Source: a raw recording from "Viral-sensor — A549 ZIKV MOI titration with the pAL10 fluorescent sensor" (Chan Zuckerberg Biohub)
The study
Live A549 human lung adenocarcinoma cells carrying a fluorescent Zika-virus sensor were filmed on a Dragonfly confocal, in one uninfected control well and in wells given Zika virus at MOI 0.2, 1 or 5 (16 fields each).

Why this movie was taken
It is one of 16 MOI 1 fields in a viral-sensor timelapse collection, not selected for what it shows. Fields of one well can overlap and are not independent replicates. Left: pAL10 fluorescence (white), a projection that may not span the full cell depth. Right: label-free phase of the same field, one plane. From general knowledge, not the record, flavivirus sensors of this kind are anchored in the endoplasmic reticulum and move into the nucleus once cut by the viral protease. Scale 0.412 µm per pixel (each panel 512 pixels, about 211 µm, in the original file). 100 frames, 30 min apart, 0 to 49.5 h after the first frame; time since infection is not recorded. Contrast is fixed across movies, gamma 0.7; the brightest parts can saturate. Bleaching, drift and focus are uncorrected.

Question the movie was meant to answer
In cells given Zika virus at MOI 1, does the sensor's brightness or location change over time, in which cells and when, and do cell shape, number or phase appearance change?

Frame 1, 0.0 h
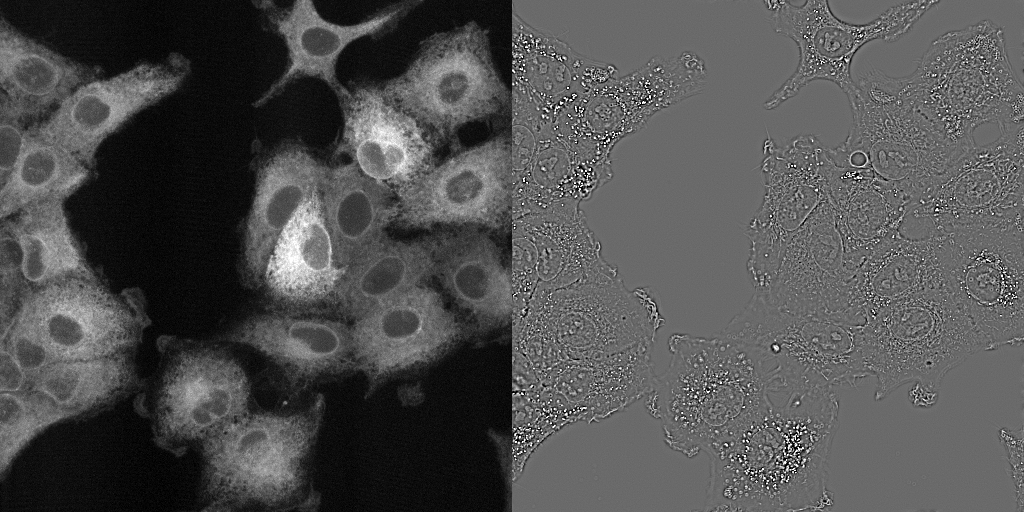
These A549 lung epithelial cells carry pAL10, a sensor that flavivirus designs of this kind usually anchor in the endoplasmic reticulum (ER). Zika virus translates its genome as a single polyprotein at the ER membrane, and its NS2B-NS3 protease cuts that polyprotein there. In such designs the protease also cuts the sensor, freeing the fluorescent part to enter the nucleus, so a filling nucleus would report active viral protease in that cell.

At this first frame the sensor looks largely uncut. It fills a fine, reticular cytoplasm and rims the nuclei, as expected because the nuclear envelope is continuous with the ER, while the nuclear interiors stay darker than the cytoplasm. The grey inside the nuclei of the brightest cells is probably signal from ER above or below, or a little free sensor, and is not evidence of cleavage. Cells differ several-fold in brightness, most likely through unequal sensor expression, so each is best judged by its own nucleus-to-cytoplasm ratio.

The cells look healthy: phase shows them spread flat in islands, with ruffled free edges, visible nuclei and granules, probably vesicles or lipid droplets, clustered around some nuclei. A few nuclei are lobed or paired, which is common in this cancer line. At MOI 1, random delivery would leave about a third of cells without an infectious particle at first, so responses should be staggered.

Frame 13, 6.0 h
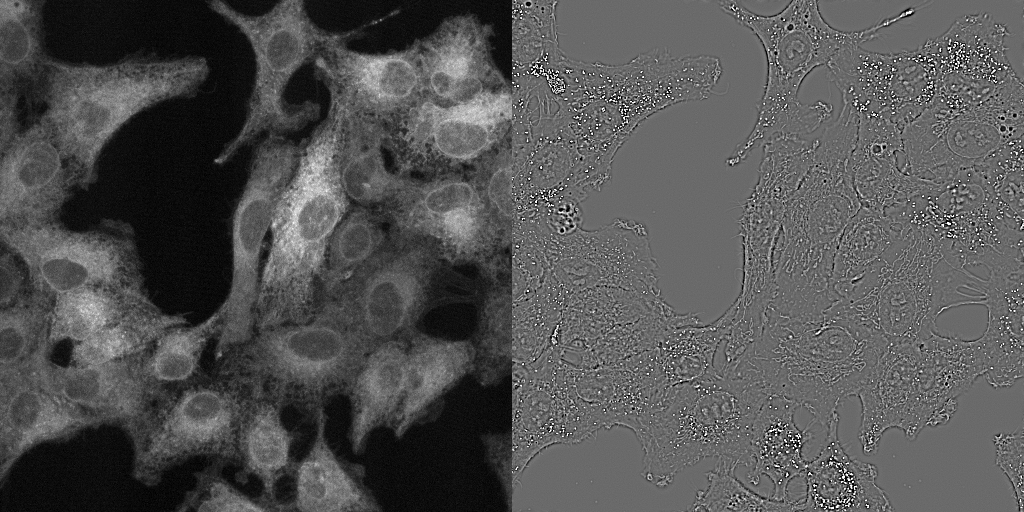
The cells spent these six hours growing and moving, with no clear sign yet of viral protease activity. Seven cells divide. Each rounds up, holding on by retraction fibres, and splits into two daughters that respread within an hour or two. Mitotic cells keep the sensor out of a central dark zone, probably the chromosomes. The granule-rich cell near the bottom rounds up at 5 h, and two granule-laden cells, probably its daughters, sit there by 6 h. Seven divisions among roughly two dozen cells in six hours is at least as fast as A549's usual doubling time of about a day, so any early infection has not visibly stopped the cycle.

The sensor still marks the ER and nuclear rims. Some nuclei look greyer relative to their cytoplasm, but this varies from hour to hour, so focus and cell flattening could explain it. The brightest cell dims as it spreads and elongates; thinning or bleaching could account for that. Migrating cells also bridge the lower part of the gap between islands.

The bright cell's "paired" nucleus became one oval by 1 h, so it was probably folded.

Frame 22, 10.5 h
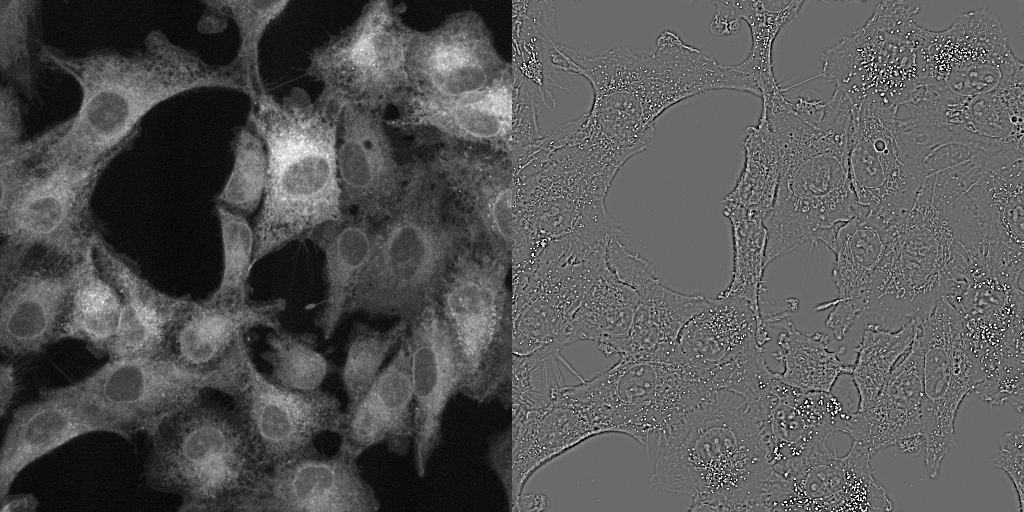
The cells keep dividing and migrating, and the sensor still gives no clear sign of viral protease. Two more divide between 9 and 10.5 h. The slender cell beside the brightest one has become two blebbing daughters by 10 h, aligned along its former long axis; they have flattened half an hour later. The broad, dim cell below has rounded up at 10 h, anchored by retraction fibres, and is two daughters by 10.5 h. Its withdrawal, along with the bright cell pulling in its tail, opens a hole in the sheet, so the gap reflects shape change, not cell death. The new daughters' nuclei contrast weakly with their cytoplasm, most likely because the cells are still thick.

Elsewhere nuclei look darker around 8–9 h and greyer again by 10 h, with rims retained; this reversal favours focus or cell thickness over progressive cleavage. One cell keeps a round, sensor-free inclusion, possibly a vacuole or lipid droplet, which does not grow and is not evidence of infection. Meanwhile the upper-left cell stretches across to its neighbour, bridging the gap's upper side.

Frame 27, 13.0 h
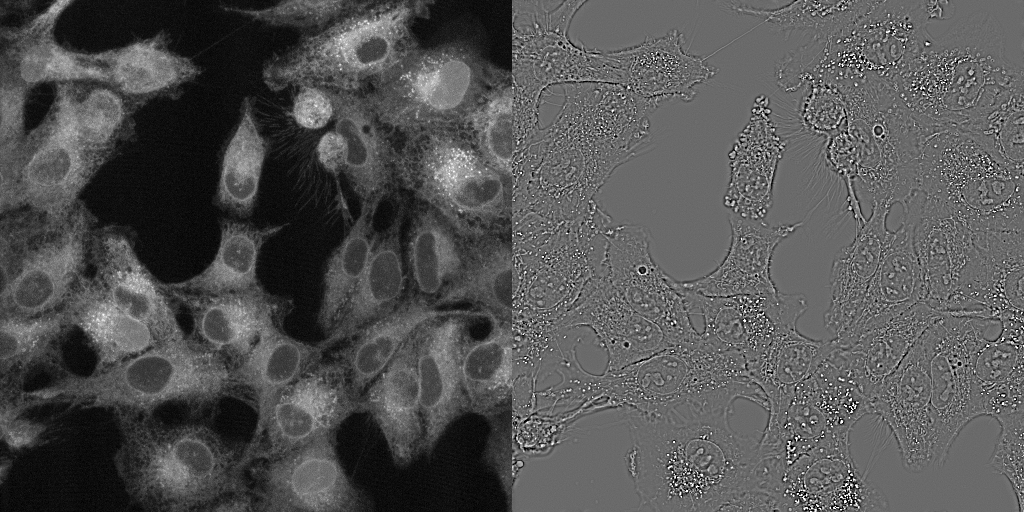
Two cells now give the first credible signs of viral protease activity. In the upper-right cell, the nucleus was rimmed and no brighter than its cytoplasm at 11.5 h, then fills steadily through 12, 12.5 and 13 h until it outshines the peripheral ER. Most neighbours' nuclei stay dark in the same frames, so focus is an unlikely cause; cleaved sensor entering the nucleus fits better. A lower-left cell follows closely: its nucleus is rimmed and darker than the perinuclear ER at 11 h, greys at 12 h and is evenly filled by 13 h. Sensor puncta gather beside the nucleus in the upper-right cell and a neighbour below it, possibly remodelled ER or sensor in vesicles; the neighbour's nucleus remains darker, so puncta alone do not show cleavage.

Division continues. A second broad, dim cell, lying above the pair born by 10.5 h, rounds at 11.5 h and its daughters respread by 13 h; the upper-left cell also appears to divide. The brightest cell contracts, loses its nuclear outline and becomes two round bodies held by retraction fibres, probably daughters, though death by fragmentation is not excluded until they respread.

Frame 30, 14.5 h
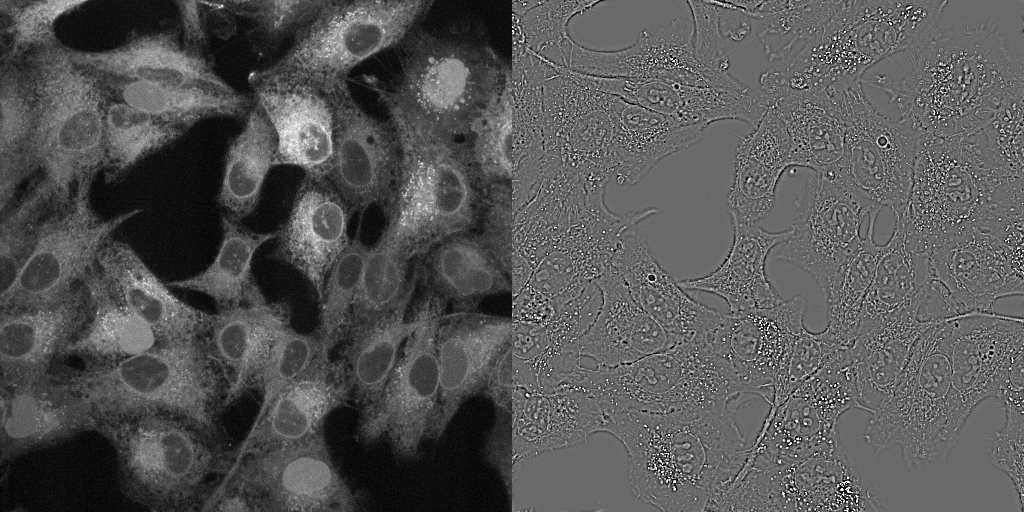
Viral protease activity now looks convincing in several cells. In the upper-right cell the nucleus keeps brightening while the surrounding cytoplasm dims and loses its fine puncta, as expected if the protease depletes the ER-bound sensor and the freed part collects in the nucleus. The remaining cytoplasmic signal sits in larger round bodies beside the nucleus, possibly rearranged ER or vesicles. The lower-left cell's nucleus also brightens, and the bottom cell's nucleus, still rimmed at 13 h, fills until the rim disappears. An upper-left cell and one in the lower-left corner show filled nuclei too, though movement or rounding hides their earlier state. Dark-nucleus neighbours persist beside them, fitting cell-by-cell infection timing. Phase shows these cells still spread, so nuclear filling precedes any obvious damage.

The brightest cell did divide: its two round bodies respread as daughters with rimmed, darker nuclei by 14.5 h, ruling out fragmentation. Bright intranuclear streaks are probably trapped or infolded ER membrane, not freed sensor, which should spread diffusely.

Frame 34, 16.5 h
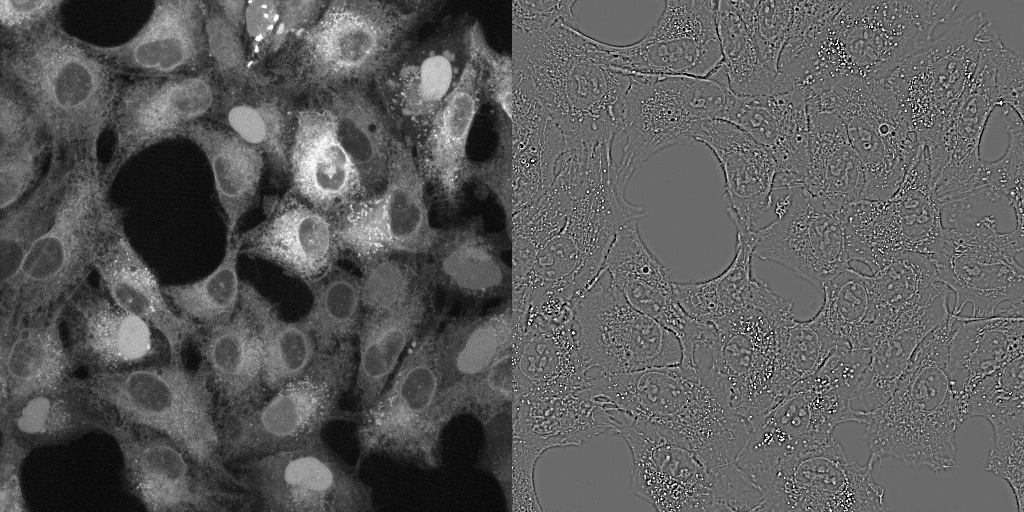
Cleaved sensor keeps accumulating in the cells that responded first, and viral protease activity now appears in more of them. In the upper-right and lower-left cells the nuclei brighten further. The upper-left cell's nucleus does the same as the cell migrates toward the brightest cell, strengthening its tentative call. On the right side, two more cells join: a folded nucleus still rimmed at 14.5 h becomes an even, filled shape, and a lower one brightens past its cytoplasm. A nearby dim nucleus also loses its rim, but less clearly. Other nuclei merely grey and darken between frames, probably with focus.

The upper-right nucleus becomes smaller and smoother, displaced beside a rounded, puncta-ringed cytoplasmic region, while the bottom cell's nucleus becomes more notched. In other infected cells, Zika gathers most of the ER into one large compartment beside the nucleus, which is typically bent into a concave, bean-like shape against it (PMC8699624), so this may be similar.

The bright daughters and the punctate neighbour keep darker, rimmed nuclei, again showing puncta alone do not signal cleavage. Phase shows responding cells still spread, without obvious death.

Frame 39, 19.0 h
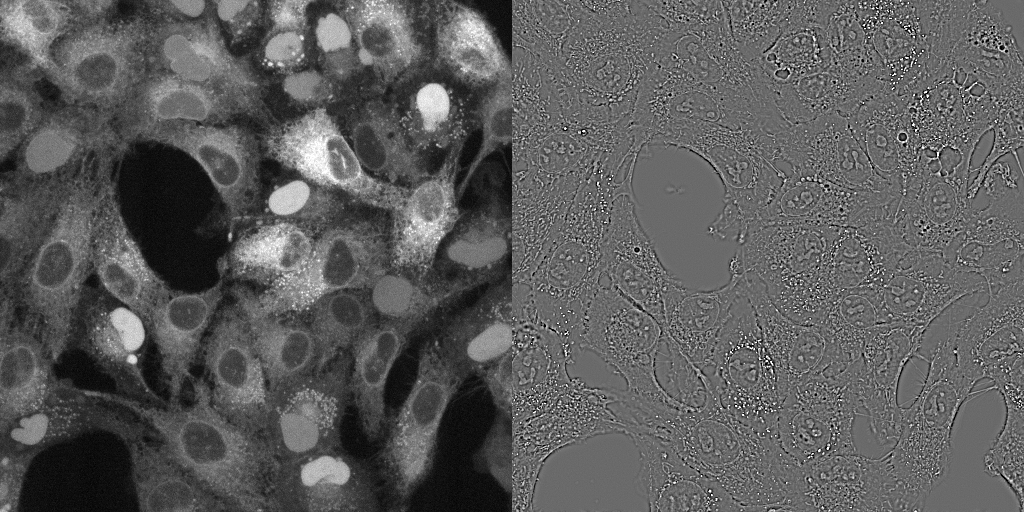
Viral protease activity is spreading cell by cell, and some early responders now look structurally altered. The central cell whose nucleus had lost its rim less clearly now has an evenly filled one, confirming that call. The granule-rich bottom-centre cell's nucleus loses its rim and fills by about 18 h as larger sensor bodies gather beside it. A left-edge nucleus and a folded upper-left one also fill progressively.

In early responders, the upper-right nucleus brightens and extends a stubby lobe toward its puncta-ringed cytoplasm, while the lower-left and bottom nuclei become kidney-shaped, consistent with perinuclear remodelling pushing on them. Phase now shows large, clear, vacuole-like bodies in or beside the upper-right cell and a filled-nucleus cell at the top. Zika causes ER-derived vacuoles in other epithelial cells, but macropinosomes or gaps between cells remain possible.

The bright daughters and punctate neighbour still return to dark, rimmed nuclei after brief greying. Migrating cells close the central cleft, and no cell death is evident.

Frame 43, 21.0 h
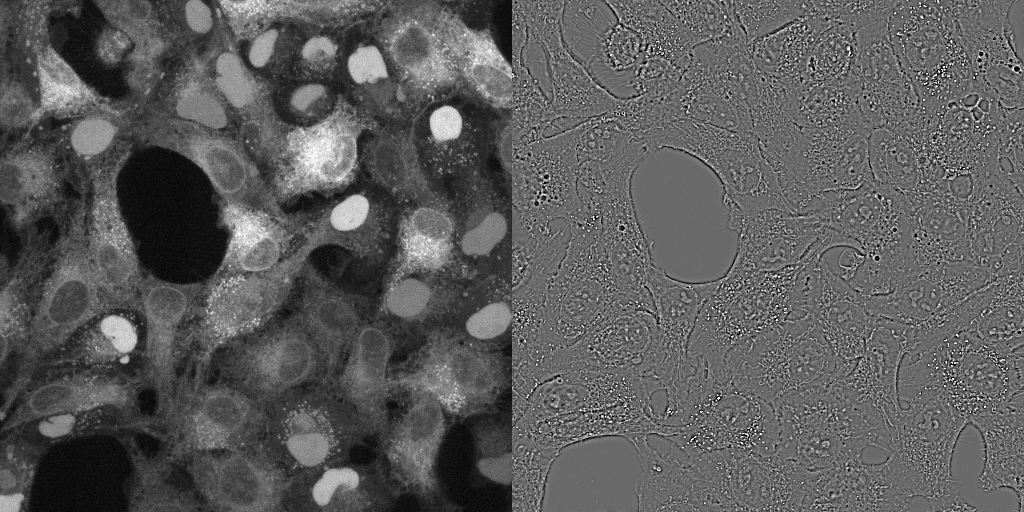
The infected population keeps diverging: early responders hold bright nuclei while another cell joins them. In the upper left, the nucleus just below the folded responder was rimmed and about as grey as its cytoplasm at 19 h. It then fills steadily and loses its rim by 21 h, fitting new viral protease activity. The responder between the two bright daughters keeps its bright nucleus as it shifts rightward, so sensor cleavage has not immobilised it.

At the top, two filled nuclei are bent into a crescent and a near-ring around rounded cytoplasm, extending the pattern of probable ER remodelling. The upper-right nucleus retracts its stubby lobe, so that shape was transient; clear bodies persist beside it.

An upper-left cell with a dark, rimmed nucleus contracts at 20.5 h and is rounded on retraction fibres by 21 h, probably entering mitosis, though daughters are not yet visible. A puncta-rich cell withdraws from the centre, opening a gap that neighbouring cytoplasm begins to cover. Both bright daughters still retain rimmed nuclei, and no death is evident.

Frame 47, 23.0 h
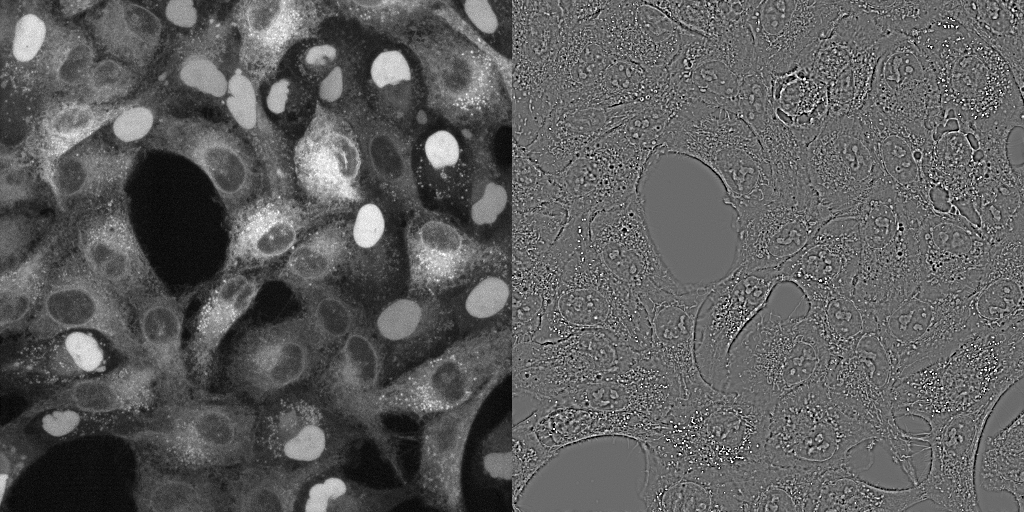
Uninfected-looking cells keep dividing while early responders change further in structure. The puncta-rich cell that withdrew from the centre was entering mitosis: it rounds on long retraction fibres at 21.5 h, is two bodies by 22 h, and its daughters are respreading by 23 h. The upper-left cell also completes division, leaving two adjacent daughters. In both pairs the nuclei come back dark and rimmed, so the sensor is again mostly ER-bound, with no sign of viral protease. The divided sheet leaves a shrinking central gap, not a dead cell's space.

No nucleus convincingly starts filling here; the bright one at the upper-left corner moved in from outside the field. Among the top responders, two filled nuclei become smaller and narrower, and phase shows a coarse, ring-like refractile structure by one of them from 22 h. The clear bodies around the upper-right cell also become more extensive. This could be virus-induced vacuolation and early cytopathic change, but membrane ruffling or gaps between cells remain possible, and no responder has yet clearly died.

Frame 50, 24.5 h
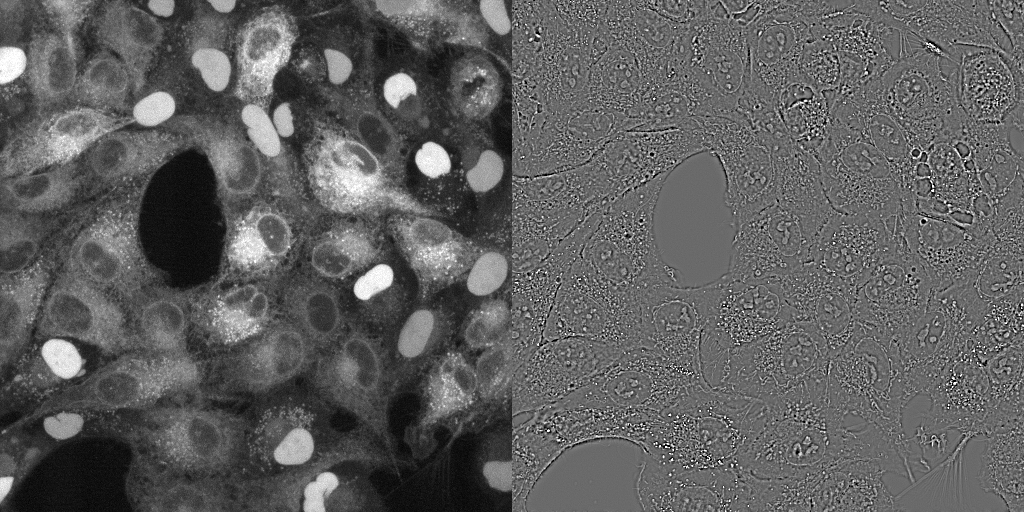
Early responders keep changing shape, but none has clearly died. At the top, a crescent nucleus shrinks and dims by 23.5 h, leaving only a faint remnant and puncta by 24 h. Freed sensor leaking from a failing nucleus would do this, but phase still shows the cell's granular body spread and intact, so the nucleus moving out of the imaged depth is as likely. Its narrow-nucleus neighbour keeps its bright sensor, but phase shows its refractile ring becoming a compact, coarse granular body, suggesting contraction or degeneration. The clear bodies around the upper-right responder become rounder and more numerous, favouring vacuolation over simple gaps. The central responder's nucleus bends from oval to dumbbell, like earlier responders.

Cells with dark nuclei still divide. The punctate lower-right cell contracts onto long fibres at 23.5 h and apparently leaves daughters by 24.5 h, and an upper-right cell rounds with a sensor-free central zone, probably chromosomes. Spreading cells close the small central gap. No nucleus convincingly starts filling, and the bright daughters stay rimmed.

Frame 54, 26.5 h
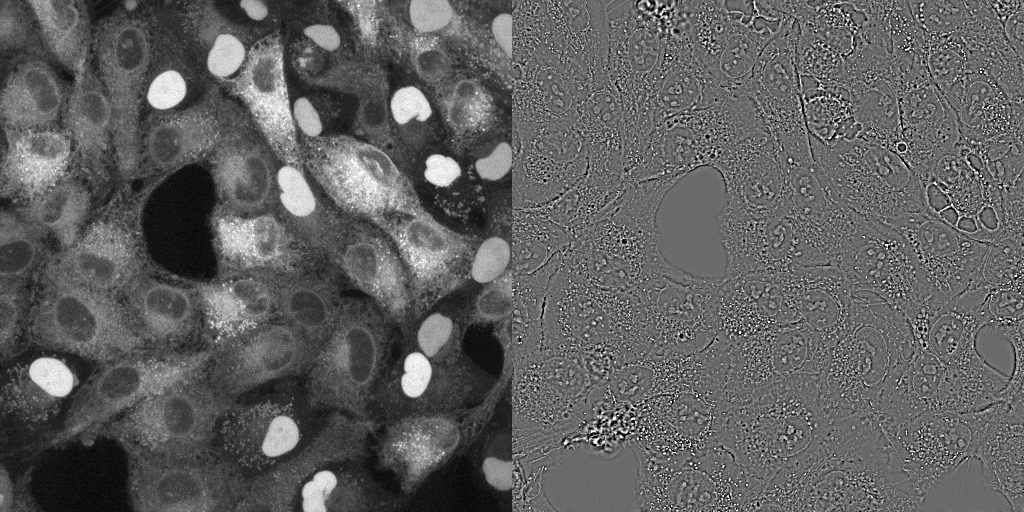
Infection now appears to be killing cells. The dim-nucleus responder at the edge of the lower-left gap breaks its nucleus into lobes at 25 h and loses its sensor signal by 25.5 h, as phase shows its body collapsed into a coarse, refractile clump with blebs. A responder at the top edge probably does the same: its filled nucleus disappears by 25.5 h where a similar clump appears. Collapse accompanying sensor loss favours membrane rupture and leakage over drift from focus, but the death pathway cannot be identified. The crescent-nucleus cell at the top has not followed them: its faint nuclear remnant and puncta persist in an uncollapsed body.

Other responders persist. The upper-right cell's nucleus becomes more scalloped beside enlarged clear bodies, while the bright-nucleus cell right of centre travels roughly 40 µm, so protease activity and motility still coexist. The narrow-nucleus cell at the top survives beside its granular body.

The rounded upper-right cell apparently leaves two daughters with dark, rimmed nuclei. The bright daughters remain rimmed too, and no clear new nuclear filling appears.

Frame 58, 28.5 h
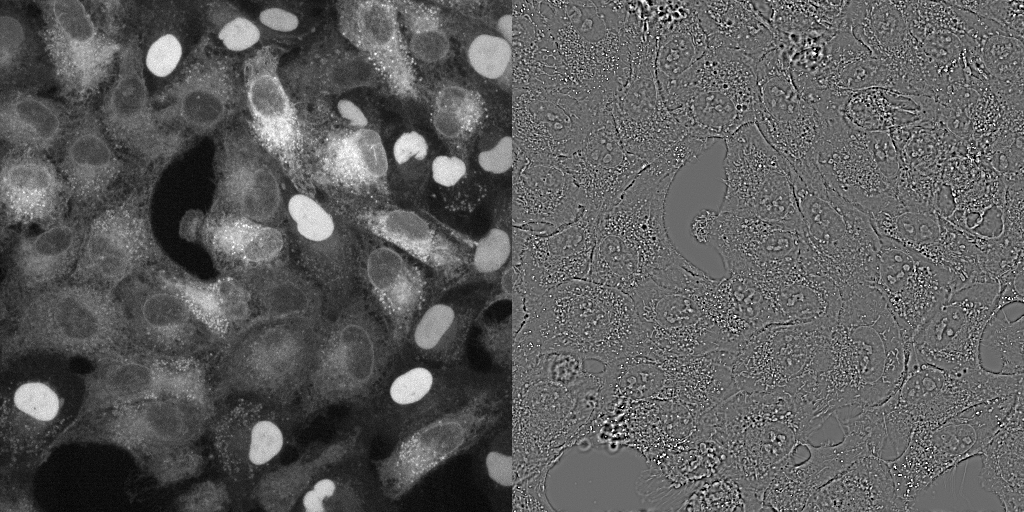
Infected and uninfected-looking cells continue on separate courses, with no convincing new protease activity. At 28.5 h many nuclei grey together but keep their rims, including those of the bright daughters, so a focus shift is likelier than cleavage.

At the top, the crescent-nucleus responder now dies. Its faint nuclear remnant lasts in a shrinking round body until 27 h, then the sensor is gone by 27.5 h as phase shows the cell turning into a coarse, refractile clump. Sudden loss together with collapse fits membrane rupture, at the same time rather than hours before. Its narrow-nucleus neighbour persists as its granular body loosens and elongates. The notched upper-right nucleus becomes smaller, while the nearby clear bodies shrink, so these are not simply enlarging vacuoles. By contrast, the lower-right kidney-shaped nucleus smooths into an oval; its deformation is reversible.

Neighbours narrow the central gap, and the lower bright daughter, now granule-rich, pushes a lobed protrusion into it from 28 h, evidence of continued motility. A dim bottom-edge cell rounds up by 28 h and divides.

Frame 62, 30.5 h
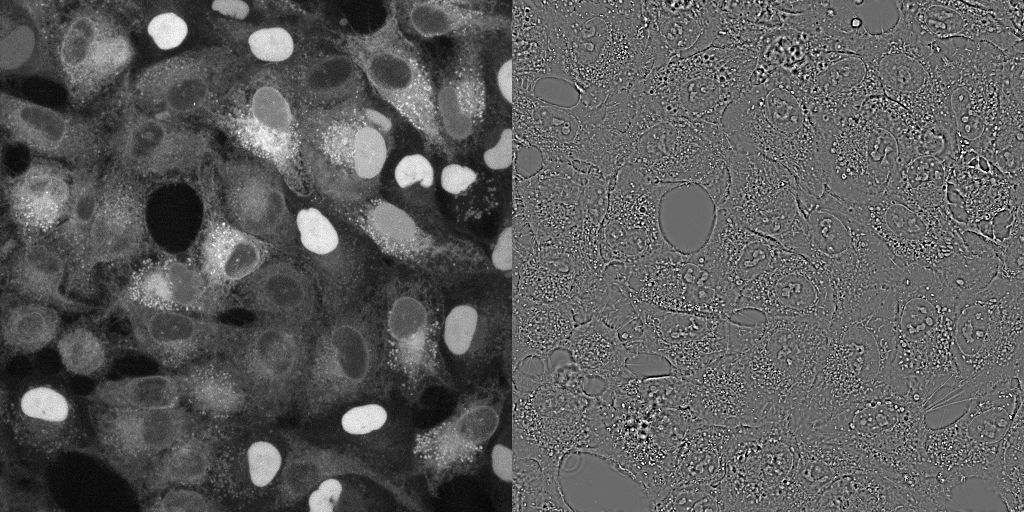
A second wave of viral protease activity now appears, about eight hours after the last convincing new responder. The elongated puncta-rich cell right of centre fills its nucleus steadily from 29 h, losing its rim by 30.5 h as its fine peripheral ER signal fades and puncta remain. The cell below it follows from 29.5 h, more weakly. The upper bright daughter, rimmed since 14.5 h, fills smoothly over the same hour, as does a bright cell above it that moved in from the top edge, and a lobed upper-right nucleus is losing its rim. The lower bright daughter beside the gap only greys, then returns to a dark, rimmed nucleus at 30.5 h. Focus therefore cannot explain the others, and sisters born together have parted: one has active protease, the other none detectable. A lag of roughly 16 h after the first responders would fit spread of progeny virus, but slow primary infections are possible.

Other cells still cycle: a dim left-side cell rounds on retraction fibres with a sensor-free central zone at 29.5 h, separates by 30 h and respreads as two daughters. The lower bright daughter's lobed protrusion withdraws by 29 h, while surrounding cells shrink the central gap. Early responders keep bright nuclei, without a clear new death.

